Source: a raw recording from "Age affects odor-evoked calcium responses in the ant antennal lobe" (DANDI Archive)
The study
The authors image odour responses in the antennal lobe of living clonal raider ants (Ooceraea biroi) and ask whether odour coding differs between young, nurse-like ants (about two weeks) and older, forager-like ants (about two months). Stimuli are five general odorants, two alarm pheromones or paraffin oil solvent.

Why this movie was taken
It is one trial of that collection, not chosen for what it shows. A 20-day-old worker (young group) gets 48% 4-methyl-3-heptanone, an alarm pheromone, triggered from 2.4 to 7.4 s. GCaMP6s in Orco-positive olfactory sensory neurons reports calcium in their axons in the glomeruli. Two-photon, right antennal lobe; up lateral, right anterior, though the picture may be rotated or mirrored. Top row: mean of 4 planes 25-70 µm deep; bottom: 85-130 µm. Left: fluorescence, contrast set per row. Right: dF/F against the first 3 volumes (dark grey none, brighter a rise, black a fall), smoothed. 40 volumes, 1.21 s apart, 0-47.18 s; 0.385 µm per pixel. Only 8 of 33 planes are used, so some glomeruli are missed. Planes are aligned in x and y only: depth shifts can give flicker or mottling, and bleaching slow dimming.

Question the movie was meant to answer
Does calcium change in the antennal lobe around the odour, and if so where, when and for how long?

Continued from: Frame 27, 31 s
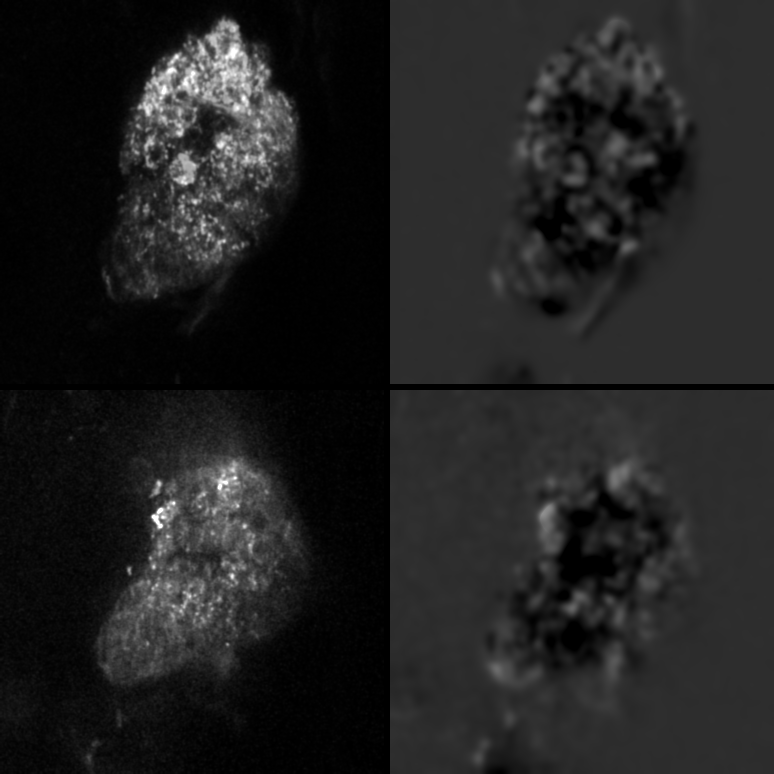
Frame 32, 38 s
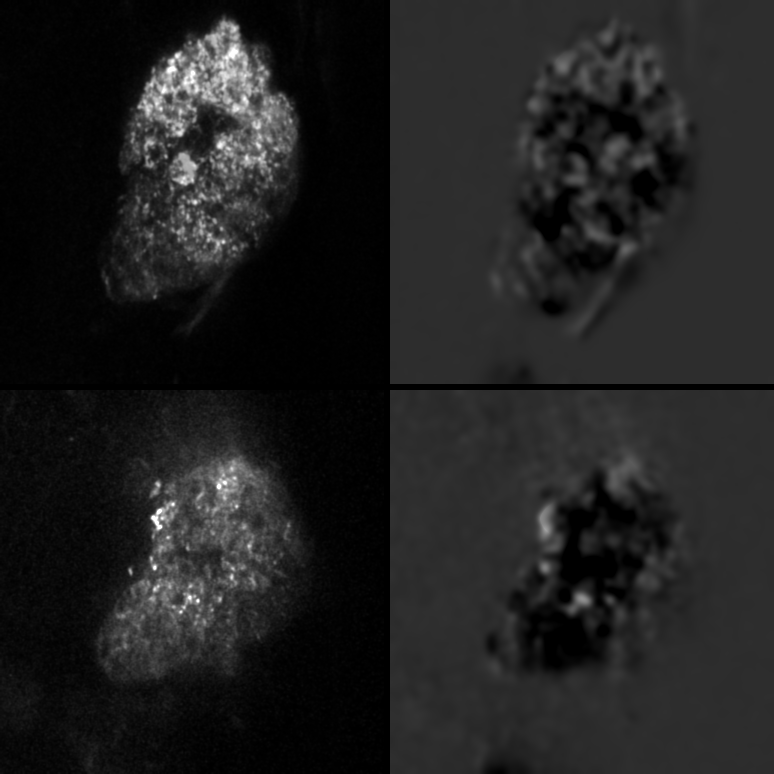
The posterior-medial terminals continue to lose their odour-linked signal, while the brain keeps rocking in depth some 30 s after the trigger ended. The sinking described at 31 s did not continue: the raised rim at the deep lobe's posterior-medial end fades by 34-35 s, partly returns at 36 s and is almost gone at 38 s. The small structures beyond that end weaken, return and disappear nearly in step, so tissue entering and leaving the planes explains the rim better than calcium.

The compact cluster of terminals medial to the deep cleft, which emerged from 28 s, behaves differently. It brightens sharply at 33 s, to about 1.6 times its level at 0-1 s, and stays raised through 38 s while the rim comes and goes. Spontaneous calcium in a few axons could do this, but the cluster is smaller than the glomerulus beside the core and could be bright terminals shifted into view; it starts far too late to be a direct odour response.

In the shallower planes, the rounded rise across the core is again distinct at 34 and 38 s, so the breakup at 31 s was not its end. Its waxing and waning favours movement over sustained input.

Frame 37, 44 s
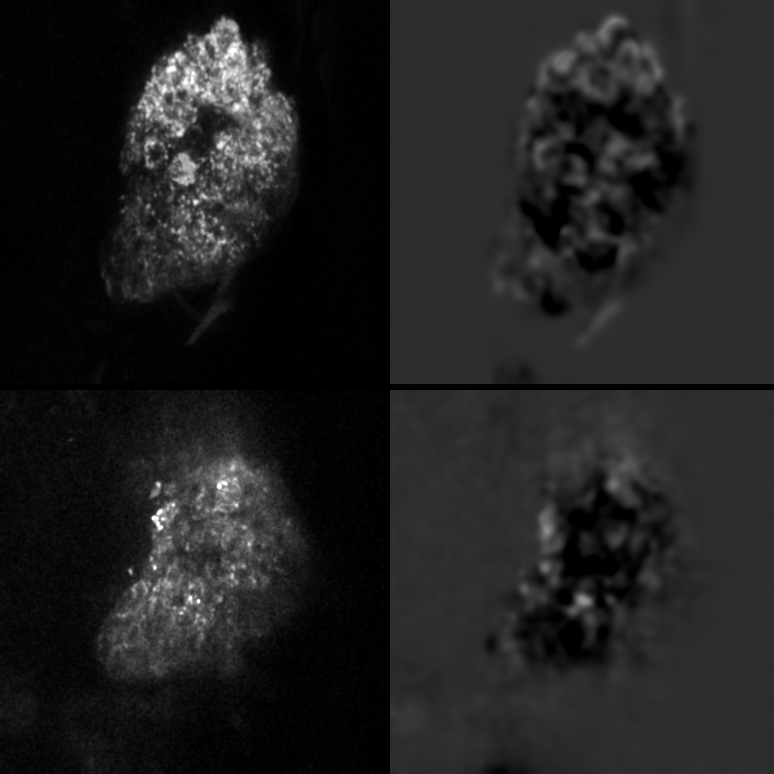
The posterior-medial terminals have fallen close to their resting level, ending the one signal that followed the odour, and no other sensory axons change with it. The brain is quieter until another small displacement at 44 s. From 38 to 42 s the shallow terminals largely hold their pattern, with a below-baseline rim at the lateral tip by 42 s. At 44 s that rim gives way to a raised crescent, a posterior glomerulus shows as a clearer ring around a dim centre, and the process outside the lobe broadens and forks. These changes arrive together in separate structures, so a shift in depth or tilt explains them better than calcium.

The compact deep cluster remains raised, stronger around 41-42 s than just before or at 44 s. Some 16 s after it emerged, a single brief calcium event is unlikely; repeated firing or bright terminals held in view remain possible. The posterior-edge puncta break into beads at 42 s and partly rejoin at 44 s, again suggesting movement. The glomerulus beside the core remains a bright disc with only a partial rise, giving no support for sustained odour input there.

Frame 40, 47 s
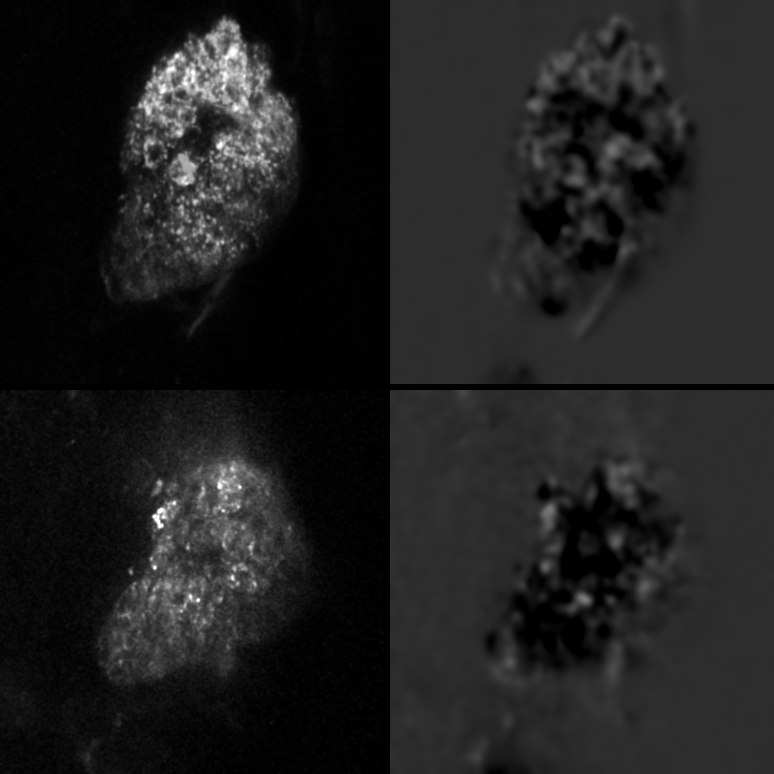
The recording ends with the posterior-medial terminals back near rest and the brain still rocking in depth, about 40 s after the trigger ended. At 46 s the process outside the shallow lobe dims and the ringed posterior glomerulus loses its raised rim; both largely return at 47 s, as expected for a brief displacement. The process comes back as a single unforked strand and the lateral crescent breaks up, so the tissue does not exactly regain its 44 s position. The deep posterior-medial end again gains a raised rim, with small structures beyond it and a clearer cleft, repeating the 24 and 31 s state.

The compact deep cluster stays raised but weaker; repeated firing or bright terminals held in view both remain possible. The glomerulus beside the core is still a bright disc, about 15% dimmer than at 0-1 s, much like the lobe as a whole. Overall, the one probable calcium response to the pheromone is the slow rise and fall at the posterior-medial tip, which I hold with moderate confidence. Movement, a displaced baseline volume and unsampled planes mean that other responses could have been missed.

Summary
Olfactory sensory neurons carry odour signals from the antenna into antennal lobe glomeruli, where calcium entering their terminals drives release onto projection neurons and local interneurons. GCaMP6s is in the sensory axons only, so the movie can report the lobe's input but not its output. At 0-1 s the terminals showed granular resting fluorescence with scattered, edge-hugging dF/F. From about 2.4 s, as the odour was triggered, the brain moved abruptly, probably in depth, and stayed displaced through 4 s. By 5-6 s it had largely returned. A thin band of terminals at the lobe's posterior-medial tip then brightened from about 7-8 s, stayed at up to about twice its resting level from 10 to 21 s, and faded to near rest by about 40-47 s. A glomerulus beside the dark core and a patch at the anterior margin looked raised from 5-6 s, but were not clearly brighter than at 0-1 s. From 16 to 47 s the brain kept rocking, with outside processes and lobe edges changing together. A compact deep cluster emerged at 28 s and stayed raised to the end without any link to the odour. The lobe ended some 20-30% dimmer than at 0-1 s, probably through bleaching and movement.

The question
Probably yes, but only in a small place. The best evidence for odour-driven calcium is the band at the posterior-medial tip of the shallower planes: it starts some 4-6 s after the trigger, outlasts the odour, and decays over about 20-30 s. A second trial of this odour in the same ant, without the opening displacement, shows a similar slow rise and fall there, which is why I prefer calcium over movement, with moderate confidence. The band is dim and thin, and slow drift in depth cannot be excluded. Two other ants given this odour also raise discrete glomeruli in the deep medial lobe, one near the posterior-medial tip; I cannot say whether it is the same glomerulus. There is no widespread response: 3-hexanone in this same ant nearly triples mean fluorescence in the deep planes, and nothing comparable happens here. The glomerulus beside the core and the anterior patch are not good candidates, because a baseline that includes the displaced volume makes them look raised. A weak or brief response could still be hidden by movement between 2 and 5 s, or lie in the unsampled planes.

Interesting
The largest displacement coincides with the odour trigger. 4-Methyl-3-heptanone does unsettle and repel this species (PMC9941220), so an alarm-related motor reaction is possible. Confidence is low: the second trial of the same odour in this ant shows no such displacement, and its 3-hexanone trial contains a large shift at about 25 s, long after the odour. Repeating pheromone, paraffin oil and no-stimulus trials while filming the body or recording muscle activity would test this.

The posterior-medial band sometimes appears with a second band beside it, as if depth movement cut a responding glomerulus at different levels. Other glomeruli appear as rings or discs at different times; a small ring near the posterior margin is present at 0, 31 and 47 s but indistinct at 5 and 16 s. Sensory terminals probably form a shell around a terminal-poor core, which I hold with moderate confidence. Imaging the tip at fine depth steps with odour and solvent, and fixed stacks co-labelling sensory axons and projection neurons, would test both ideas.

Intense puncta persist along the posterior edge of the deep planes whenever the brain is near rest. They could be large axonal varicosities, densely packed axons or autofluorescent material, and I cannot choose among these. Imaging ants without GCaMP, staining for GCaMP and a presynaptic marker, and tracing single axons would separate them.

